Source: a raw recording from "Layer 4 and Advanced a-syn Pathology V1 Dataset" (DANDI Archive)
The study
Alpha-synuclein preformed fibrils, which seed Lewy-like aggregates, were injected into mouse primary visual cortex (V1). Neuronal calcium was imaged there in vivo to follow layer 4 activity 3-6 months later and, in another mouse line, activity at advanced pathology.

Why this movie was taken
It is one of many runs in the collection, not chosen for its content. It shows live Scnn1a-Cre:GCaMP8s mouse 1085, 4 months after injection; fibrils or control is not stated. The run is labelled DG, read as drifting gratings; stimulus times are not stored. Two-photon imaging shows GCaMP8s, mainly in layer 4 excitatory neurons; it brightens when they fire and does not label aggregates. Left: fluorescence, fixed contrast. Right: same field, dF/F against each pixel's 30th percentile in this clip, 0% (black) to +97% (white); fine speckle is noise and embossed edges are tissue motion. The clip is an excerpt (raw frames 643-1242 of 1500, 10 Hz), 4 averaged per frame: 150 frames, 0.4 s apart, 0-59.6 s, so faster events are blurred. Frames were rigidly aligned (largest shift 4 px), downsized and smoothed; bleaching was not corrected. Spatial scale is not recorded; orientation may be rotated or mirrored.

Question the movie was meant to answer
During a visual stimulation run, which labelled cells in this V1 field change in calcium signal, when, and how are any changes distributed in space and time?

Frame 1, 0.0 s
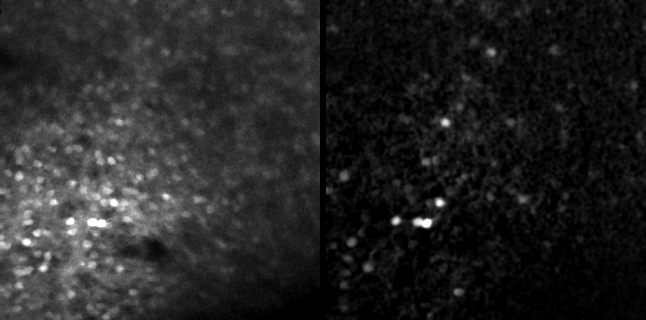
Layer 4 excitatory neurons are the main input stage of V1: they receive visual drive from the thalamus, excite one another locally, and pass the signal on, chiefly to layer 2/3. In other mouse V1 work, around 90% of layer 4 cells respond to some grating, but each prefers particular orientations and responds much less to the others (PMC7092962). Differently tuned cells are intermixed, with only weak clustering (PMC4974656), so any one grating should drive a scattered subset strongly. Spikes open voltage-gated calcium channels, and GCaMP8s reports the calcium that enters. The study asks whether seeded alpha-synuclein pathology alters this activity, but this animal's treatment is not stated and aggregates are unlabelled.

Labelled somata pack densely in one part of the field and thin out beyond it, probably because expression or the depth of the imaging plane varies. A dark gap beside them is probably a blood vessel.

The network is sparsely active as the excerpt opens, mid-run. Two touching somata, a neighbour in line with them, another close by and one farther off stand well above their own baselines, with weaker elevations in scattered cells, while most labelled neurons stay near baseline. The strongest cells cluster, which could reflect shared input or simply dense labelling. With no stimulus times, one frame cannot separate grating responses from spontaneous firing.

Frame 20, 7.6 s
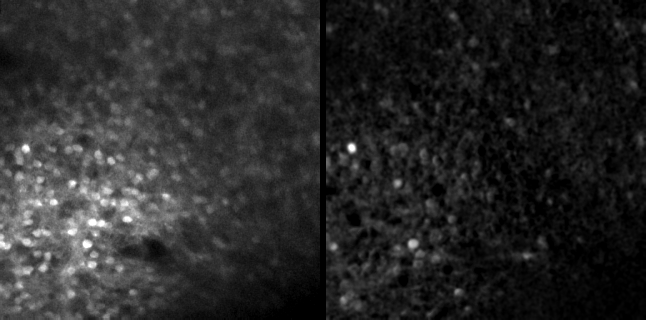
The active ensemble turned over. The four clustered neurons began falling together, but one member of the touching pair lagged: it was still at about half its peak at 1.2 s, when the others had dropped further. All were low by 2.4 s, as expected when firing stops and calcium is pumped out and GCaMP8s releases what it bound. The touching pair remained bright in raw fluorescence, so part of their brightness is resting signal.

Nearly the whole field was quiet at 2.4 s. By 3.6-4.0 s different, widely spaced somata had risen over a diffuse increase of roughly 30-40% between cells. Somata stayed sharp through it, so focus change is an unlikely cause. Axons and dendrites driven together, perhaps by a grating or an arousal change, explain it better; in layer 2/3 of V1, gratings drive such neuropil signals reliably (PMC5519560).

The new cells then diverged. One on the sparse side peaked at 4.0 s and slowly faded. One at the edge of the dense region rose at 3.6 s, sagged by 4.8 s, then jumped at 5.2 s and stayed high through 7.6 s, suggesting a second, sustained bout of firing. Another peaked, dropped at 5.2 s and recovered by 6.4 s, consistent with separate bursts, while a third, on the dense side of the vessel-like gap, rose later. Differing tuning could explain this, but stimulus times are missing.

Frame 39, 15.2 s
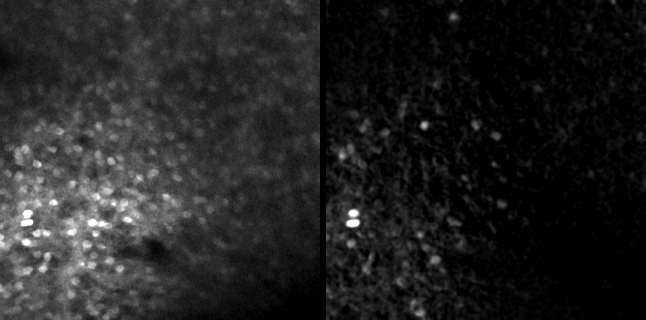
Layer 4 activity passed through two further ensembles, with only a few cells bridging the lull between them. The cells active at 7.6 s wound down: the sustained neuron at the dense region's edge had dimmed by 8.8 s and was near baseline by 10.0 s, as was the cell on the dense side of the vessel-like gap. The touching pair, apparently the same one active at the start, began rising at 9.6 s, peaked at 10.0 s and had largely decayed by 11.2 s. Their repeated joint activation fits shared input or similar tuning, though optical overlap could exaggerate it. As they decayed, a neuron cut by the field's edge rose at 10.4 s, and another at the dense region's outer side flared at 11.6 s; both then tapered over about 2 s. Edge-shaped signals at 11.2-12.4 s are motion, so weaker changes there are unreliable.

By 13.2 s nearly all cells were quiet. At 13.6 s one of two adjacent neurons rose, and by 14.0 s both were very bright, with weaker neighbours and a diffuse, probably neuropil, increase confined to the densely labelled side. At 15.2 s that diffuse signal had weakened while the pair stayed high, suggesting continued firing, and other scattered cells were moderately active. A new grating could explain this recruitment, but spontaneous activity remains possible.

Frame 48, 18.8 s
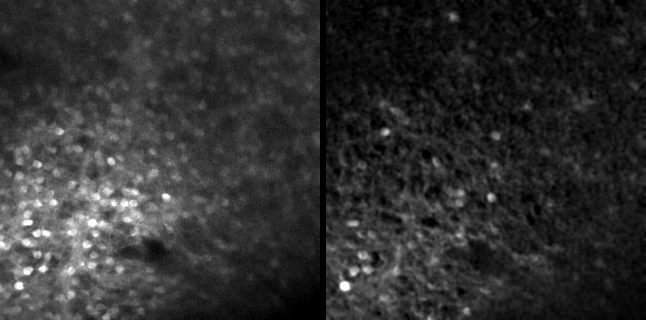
The ensemble turned over again, this time by overlap rather than through a complete lull. By 16.0 s a neuron at the margin of the dense region had risen from near baseline to one of the strongest signals, while a cell beside the active pair and another near the vessel-like gap peaked and then faded over the next second or so. One member of the pair wound down to near baseline by about 18 s; the other fell only to about half and held there through 18.8 s. They are therefore separable cells, and the second was probably still firing, since GCaMP8s usually decays faster than that after spiking stops.

The margin neuron partly declined by 17.6 s, then rebounded by 18.8 s, consistent with renewed firing, and nearby cells stayed moderately active. Diffuse signal rose at 16.0 s, collapsed at 17.2-18.0 s and returned by 18.8 s, when another neuron at the dense region's edge was recruited. Somata stayed sharp throughout, which favours shared neuropil drive; small sideways movement explains the embossed edges.

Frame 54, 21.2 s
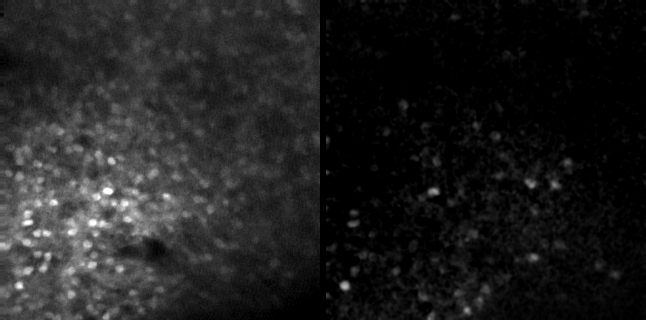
The active ensemble was replaced again, but its cells ended at different times, so single neurons were not switched off together. The strongest neuron, at the margin of the dense region, stayed near its peak until about 20.4 s and had clearly declined by 21.2 s, suggesting prolonged firing that then slackened. Its close companions and two cells at the region's other edge faded earlier, mostly between 19.2 and 20.4 s. A neuron on the dense side of the vessel-like gap flared briefly at 19.2-19.6 s, while one beyond the gap rose by about 19.6 s and lasted longer. At 20.8 s a neuron inside the dense region rose and was still raised at 21.2 s, consistent with new drive.

The diffuse signal then dropped by about 10% within 0.4 s, on the sparse side as much as in the dense region. Neuropil calcium can fall this quickly, and a field-wide drop fits a shared input ending. Slightly smeared somata and dark cell outlines at 20.0-20.8 s show that refocusing also contributed. Two cells on the sparse side that emerged at 21.2 s may therefore be newly active or newly in focus.

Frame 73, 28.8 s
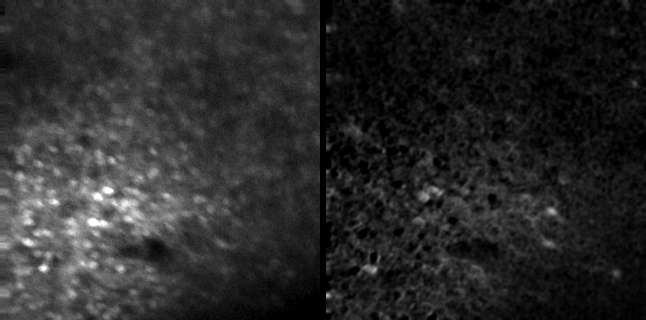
Layer 4 recruited one strong, brief ensemble and then fell into a lull. The touching pair, probably the one active at the start, rose again as a strong movement episode blurred the field at 22.0 s. One member was already high in that frame and the other followed about 0.4 s later at a lower level; from 23.6 s they decayed in parallel. At 0.0 and 10.0 s the other member was at least as strong, so the two probably share input without firing in fixed proportion. Cells at the outer side of the dense region and a few on the sparse side were also active at 23.2-23.6 s, and a neuron cut by the field's edge peaked at 24.0 s.

Most faded by 24.8 s, and the field was quietest at 26.0 s, consistent with low drive. At 26.8-28.0 s signals were weak and scattered, except that the field-edge neuron fired strongly again.

The background had already risen by 28.4 s while somata were still sharp, which favours shared neuropil activity. At 28.8 s raw cells blurred and many appeared as dark holes, so the focal plane had shifted, perhaps because the animal moved, rather than neurons being silenced together. Two brighter spots on the sparse side may be new firing, but movement makes them uncertain.

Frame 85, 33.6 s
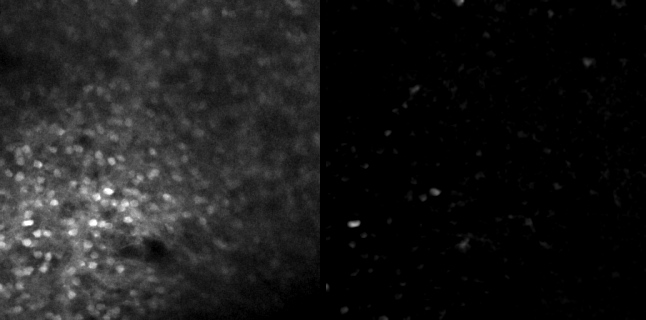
Layer 4 moves from a movement-contaminated period into another sparse ensemble. Somata sharpen again from about 30.8 s, which supports a focal shift rather than neurons silenced together at 28.8 s. At the dense region's outer corner one neuron climbs to a peak at 30.4 s and fades by 32.0 s, just as its immediate neighbour rises and holds to 32.8 s, so adjacent cells take over from one another. A neuron at the sparse margin stays moderately raised from 30.0 to 32.8 s, consistent with repeated firing. All have largely faded by 33.6 s.

At 32.8 s diffuse signal rises by over 10% across nearly the whole field while somata stay sharp, making shared neuropil drive the likeliest cause. A grating or arousal change could be behind it. An elongated soma, apparently the slower member of the pair active at 14-18 s, climbs steeply from 32.4 s, and two adjoining neurons deeper in the dense region rise with it. By 33.6 s the diffuse signal is gone and these cells are only partly decayed, consistent with a brief common input and longer-lasting somatic calcium.

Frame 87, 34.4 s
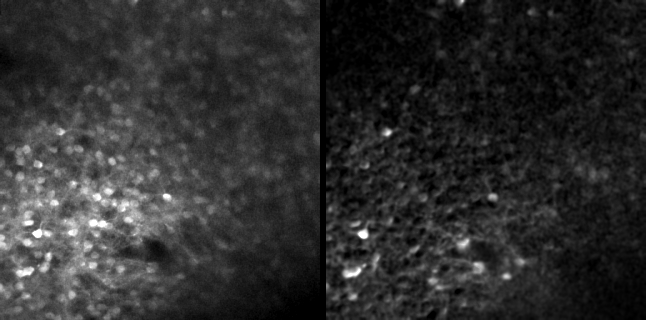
Layer 4 hands over to a new ensemble within about 0.8 s, as diffuse signal rises. The elongated soma and its two companions deeper in the dense region keep fading. A neuron beside the elongated soma is already rising at 34.0 s and is among the brightest cells by 34.4 s, with a thin process, probably a dendrite, visible from it; a second bright group nearby follows the same course. Other neurons, at the dense region's outer margin, at its sparse-side edge and around the vessel-like gap, become prominent mainly at 34.4 s. This stagger suggests firing that began at different times under shared drive.

Diffuse signal appears first as a fibre-like mesh around the gap, then spreads over nearly the whole field. Active axons and dendrites could produce it, perhaps with a grating or arousal change. However, dark cell outlines and embossed edges indicate that tissue movement contributes, so the spread and the partial-rim signals near the gap are less certain than the strong, compact somata.

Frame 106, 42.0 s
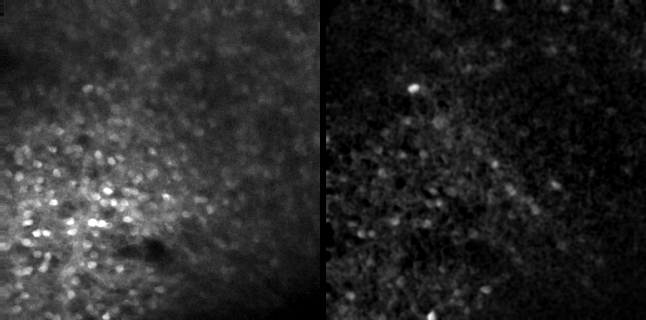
Layer 4 builds the 34.4 s ensemble into its broadest one of the clip so far, about 20 clearly active cells at 36.0 s, then thins it to a few neurons with different time courses. By 35.6 s the sparse-side edge neuron is very bright, with thin streaks beside it that are probably neurites, and cells around the vessel-like gap have become compact and strong, so the uncertain rim signals there were probably real activity. Further neurons beyond the dense region join late, peaking only at 36.8-37.2 s. The gap cells fade by 38.4 s and the edge neuron declines gradually. The outer-margin neuron stays high and strengthens again at 39.6 s, suggesting renewed firing.

The neuron that led at 34.4 s had dropped by 36.8 s but fires again at 37.6-38.0 s and 39.2 s. By 40.8 s it has dimmed while its immediate neighbour is brilliant, so adjacent cells are driven separately; another neuron deep in the dense region flares at the same moment. Diffuse signal also rises then, before somata blur at 41.2 s, so movement follows it rather than fully explaining it.

By 42.0 s those cells have faded. A cell beyond the dense region, active from 37.2 s and weaker at 40.8-41.2 s, has rebounded, consistent with renewed firing; a neuron at the field's edge has also risen.

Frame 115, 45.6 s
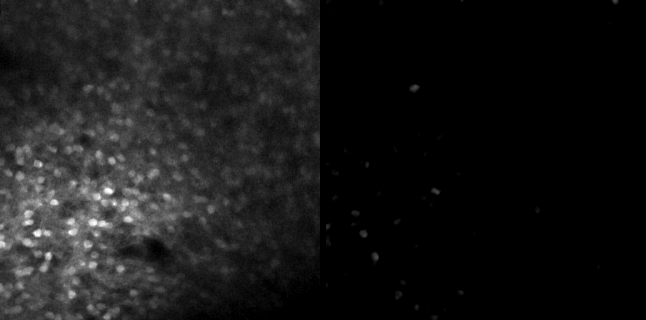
Layer 4 winds down from scattered firing into a near-complete, field-wide lull. Two neighbouring neurons at the dense region's sparse margin peak in turn, one at 42.4 s and the other at 43.2-43.6 s, and both have faded by 44.8 s. Inside the dense region one soma stays moderately active until 44.0 s, while a nearby cell fires in shorter bouts, at 41.6 and 43.2 s, again suggesting separate spike timing in neighbours. The cell beyond the dense region declines slowly but remains detectable at 45.6 s, consistent with tapering firing. The field-edge neuron stays raised until 44.0 s and is back to baseline by 45.2 s.

Streaked edges at 43.6-44.0 s show movement, so weaker signals there are unreliable. By 45.6 s diffuse signal has fallen to about 15% below its usual level everywhere, leaving only a few dim somata. Cell outlines keep their usual pattern and sharpness, so the focal plane is in place and the quiet is probably real: less shared input to axons and dendrites. Somata look crisper because there is less haze around them.

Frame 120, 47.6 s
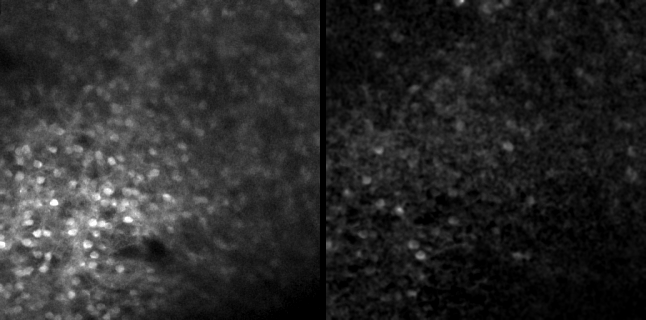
Layer 4 stays in its lull until about 46.4 s, then begins a gradual, weak reactivation. The field is quietest at 46.0 s, when the last dim somata, including the cell beyond the dense region, have nearly reached baseline. That cell flickers faintly until 47.2 s without a clear new peak.

From 46.8 s diffuse signal builds over about 0.8 s, mainly across the outer part of the dense region and the sparse side, while scattered somata rise only modestly. A neuron inside the dense region climbs from 46.4 s to become one of the brightest by 47.6 s. A cell at the field's edge is bright from 46.8 s, and one on the sparse side emerges by 47.2 s.

Such low, widespread recruitment fits returning shared input to axons and dendrites that drives few somata strongly. Cells hold their shape and position while background climbs by about 30% from its minimum, so movement explains little of it. A grating or an arousal change could supply that input.

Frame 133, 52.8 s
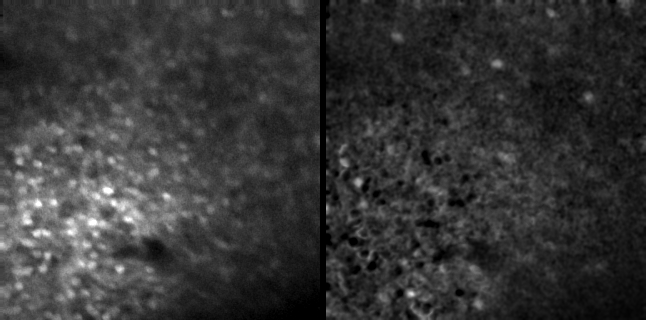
Layer 4's weak reactivation is interrupted by a brief drop in diffuse signal, then a small, strong ensemble forms before tissue movement obscures it. At 49.2 s the background falls by about 15% within 0.4 s across the field while many somata keep weak signals. Cells stay sharp and in place, so shared input to axons and dendrites probably did slacken. One compact neuron on the sparse side stands out then and is probably firing.

A neuron inside the dense region peaks at 48.0 s, falls to near baseline by 49.6 s, then fires again from 50.4 s and stays high through 52.0 s. By 51.2 s a cell at the dense region's outer side and another on the sparse side join it. Diffuse signal and neighbouring somata rise around the outer-side cell by 52.0 s, possibly reflecting local shared drive.

The background is already about 10% above its usual level at 52.0 s, with somata still sharp. Raw cells blur and dark somatic holes appear at 52.4-52.8 s, resembling the 28.8 s movement episode, so neuropil activity and defocus now overlap. The dense-region neuron drops sharply here; defocus and an ending burst cannot be separated. The sparse-side cells that remain bright are better, though still uncertain, evidence of activity.

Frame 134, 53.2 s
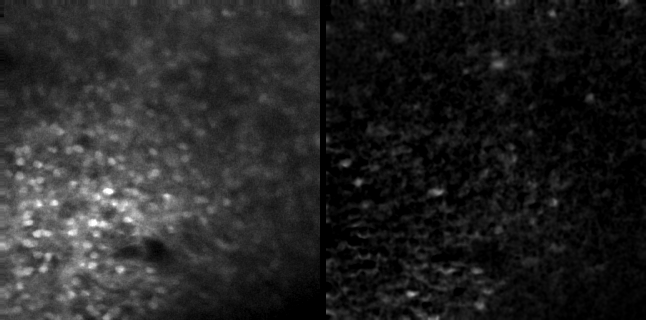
Layer 4 emerges from the movement episode with only a few neurons still elevated. Within 0.4 s the diffuse signal collapses across the whole field, while raw somata sharpen and the dark somatic holes largely disappear. The focal plane has moved back, which explains the holes and supports the view that those cells had not been silenced together. It does not explain the whole diffuse signal, which had begun to rise while somata were still sharp and also covered the sparse side; shared neuropil activity, perhaps with arousal or running, was probably falling too.

Two neurons at the dense region's outer side and one deeper in it stay above baseline through the shift, as do the sparse-side cells more weakly, which makes real activity more likely in each. Their calcium probably reflects firing that began earlier and is now tapering. The dense-region neuron that was strong until 52.0 s stays near baseline even now that cells are back in focus, so its burst had really ended.

An elongated soma inside the dense region now stands out. It is truly brighter and has not changed position, so it has probably fired, although neighbouring cells show thin rims along one side from residual sideways movement, which makes the streaked signals near the vessel-like gap unreliable.

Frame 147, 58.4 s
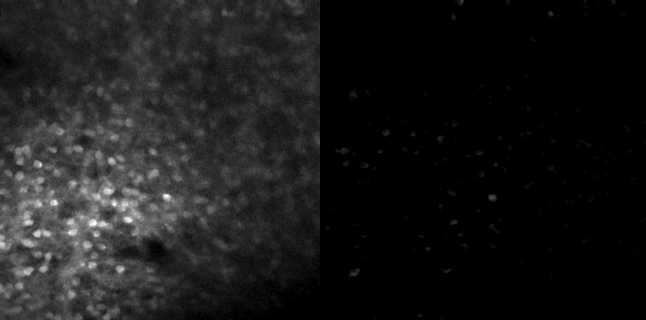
Layer 4 forms one last scattered ensemble during another movement-affected period, then falls into a near-complete lull. At 54.0-54.8 s a few compact somata stand out: one inside the dense region, beside the elongated soma of 53.2 s, one at its outer side, and one on the sparse side. A deeper neuron strengthens by 54.8 s, and a cell at the field's edge is brightest of all. Their persistence suggests firing, although the fibre-like mesh with dark somatic holes around them points to a focal shift as well as possible neuropil activity.

By 56.0 s the ensemble and diffuse signal have collapsed, leaving weak somatic signals. The diffuse signal returns faintly at 56.8 s and is gone by 57.2 s. The elongated soma brightens with it at 56.8 s and fades at once; the field is sharp and the cell stays in place, so a brief burst of firing is more likely than displacement.

At 58.4 s most cells stay near baseline, while a neuron at the dense region's sparse margin, faint at 57.6 s, has brightened modestly, consistent with a little firing.

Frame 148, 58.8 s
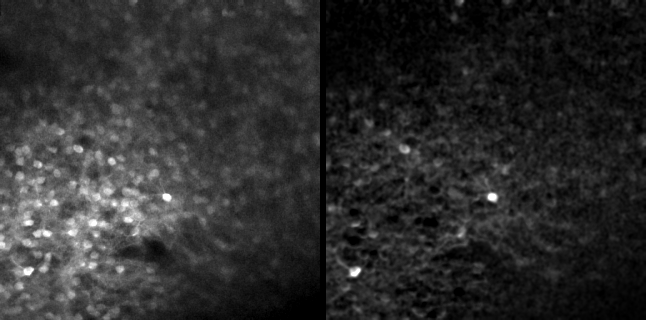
Layer 4 leaves its lull abruptly as two widely separated neurons jump from weak signals to the strongest in the field within 0.4 s. One is the sparse-margin neuron that had brightened modestly at 58.4 s, so that early rise was probably the start of a burst; it appears to be the edge neuron that was so strong at 35.6 s. The other lies deep in the dense region and was also faintly elevated at 58.4 s. Both are compact and much brighter in raw fluorescence, and thin processes, probably dendrites, now radiate from them. In other cortical neurons, spikes that propagate back into dendrites raise calcium there, which fits strong firing.

A third soma, at the dense region's outer side, rises more modestly. Diffuse signal jumps at the same time, by over a quarter in the dense region and somewhat less on the sparse side. Raw cells remain sharp, so shared drive to axons and dendrites is the likeliest cause and a focal shift is not needed. The dark somata are cells that stayed near baseline while the neuropil around them brightened; that is not evidence of inhibition.

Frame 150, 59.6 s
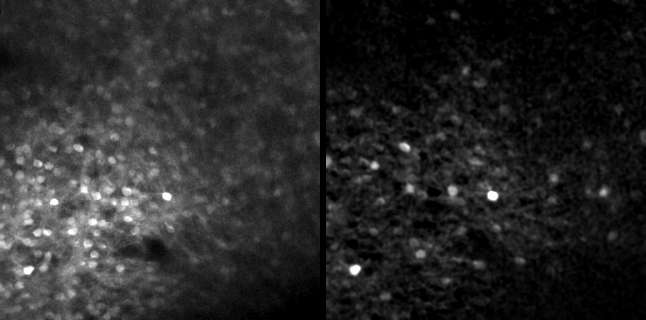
Layer 4 expands the two-cell burst into a broader, staggered ensemble that is still active when the excerpt ends. The sparse-margin neuron and the deep neuron stay at the top of the dF/F range through 59.6 s, consistent with continued firing, although display saturation hides whether they are still rising. The outer-side soma strengthens by 59.2 s and holds, while a nearby neuron and one near the vessel-like gap emerge. By 59.6 s two somata inside the dense region, in line with the margin neuron, have become distinct, and several sparse-side cells are clearer.

Diffuse signal meanwhile falls slightly, mostly on the sparse side, and the fibres beside the gap and the deep neuron's processes fade. Cells stay sharp, so dendritic calcium clearing faster than somatic calcium, as a brief shared input ends, probably explains this better than a change of focus.

This recruitment falls in step with a loose 4 s rhythm seen through the clip, in which background and new somatic activity tend to rise about 2.4-2.8 s into each 4 s block. A regularly repeated grating driving differently tuned neurons would explain both the rhythm and the scattered cells, but without stimulus times spontaneous firing remains possible for any one burst.

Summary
Layer 4 excitatory neurons receive thalamic visual input, excite one another locally and pass signals on, mainly to layer 2/3. Spiking admits calcium, which GCaMP8s reports. Throughout the movie the labelled network was sparsely active, and its active members kept changing. A clustered group active at 0.0 s was low by 2.4 s; different cells led at 3.6-7.6 s, 14.0-15.2 s and 16.0-20.4 s. A touching pair, apparently the same cells, was active at 0.0, 10.0 and 22.4-23.6 s. After a lull around 26.0 s, diffuse signal and somata rose at 32.8 s, and the broadest ensemble, about 20 clearly active cells, followed at 34.4-36.0 s. Activity thinned to a near-complete lull around 46.0 s, then recovered weakly. Two widely separated neurons brightened abruptly at 58.8 s, and others had joined by 59.6 s. Diffuse signal between cells rose and fell by tens of percent across the field, usually with somata sharp and in place, so most of it probably reflects shared activity of axons and dendrites. Brief tissue movement, clearest at 22.0, 41.2 and 52.4-52.8 s and milder at 11.6 and 28.8 s, made bright cells look dark; those holes do not show silencing.

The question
The movie answers this partly. It shows clearly that small, scattered and changing sets of compact somata rise for about one to several seconds, in both the dense region and the sparse side, while most cells stay near baseline. The frames at 0.0, 14.0, 22.4-23.6, 35.6, 42.0 and 58.8-59.6 s show this best. Some active cells are neighbours and others lie far apart; no consistent spreading wave was seen. Timing is not random: the background fluctuates with a period of 4.0 s, and new somatic activity tends to begin about 2.4-2.8 s into each 4 s block (for example 18.4, 22.4, 34.4 and 58.8 s), though many onsets fall elsewhere. The same 4 s background rhythm, aligned to the recording clock within about 0.8 s, appears in four other runs from this mouse and two others. That is what a fixed grating schedule would produce, so part of the activity is probably visually driven. Without stimulus times, individual responses still cannot be assigned to a grating, to arousal or to spontaneous firing. With treatment unstated and aggregates unlabelled, it says nothing about pathology.

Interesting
1. The touching pair repeatedly became active together, yet not in fixed proportion: one member was at least as strong at 0.0 and 10.0 s, and the other led by about 0.4 s and was stronger at 22.4 s. This could mean shared input with different tuning or excitability. Co-activation is fairly sure, its cause is not, and optical overlap may blur the difference; the 22.0 s frame is also moved. Higher-resolution imaging, signal unmixing and repeated gratings would test it.

2. The 4 s rhythm of diffuse signal probably reflects neuropil following the stimulus schedule. In layer 2/3, neuropil responds to gratings more reliably than single cells (PMC5519560), and jGCaMP8 indicators show strong neuropil signals (PMC10060165). The change scales roughly with resting brightness, which argues against stray screen light. My confidence in the rhythm is high and in its cause moderate, because an instrument fluctuation tied to the recording clock is not excluded and somatic timing followed it clearly in only some runs. Logged stimulus times, a blank-screen run and a calcium-independent reference fluorophore would settle it.

3. Some neurons stayed high for seconds while others flared briefly, and shared ensembles ended at staggered times (16.0-21.2 and 35.6-40.8 s). This probably reflects different firing durations, with moderate confidence; calcium buffering could also differ between cells. Faster imaging with simultaneous cell-attached recording, aligned to stimulus and running, would test it.

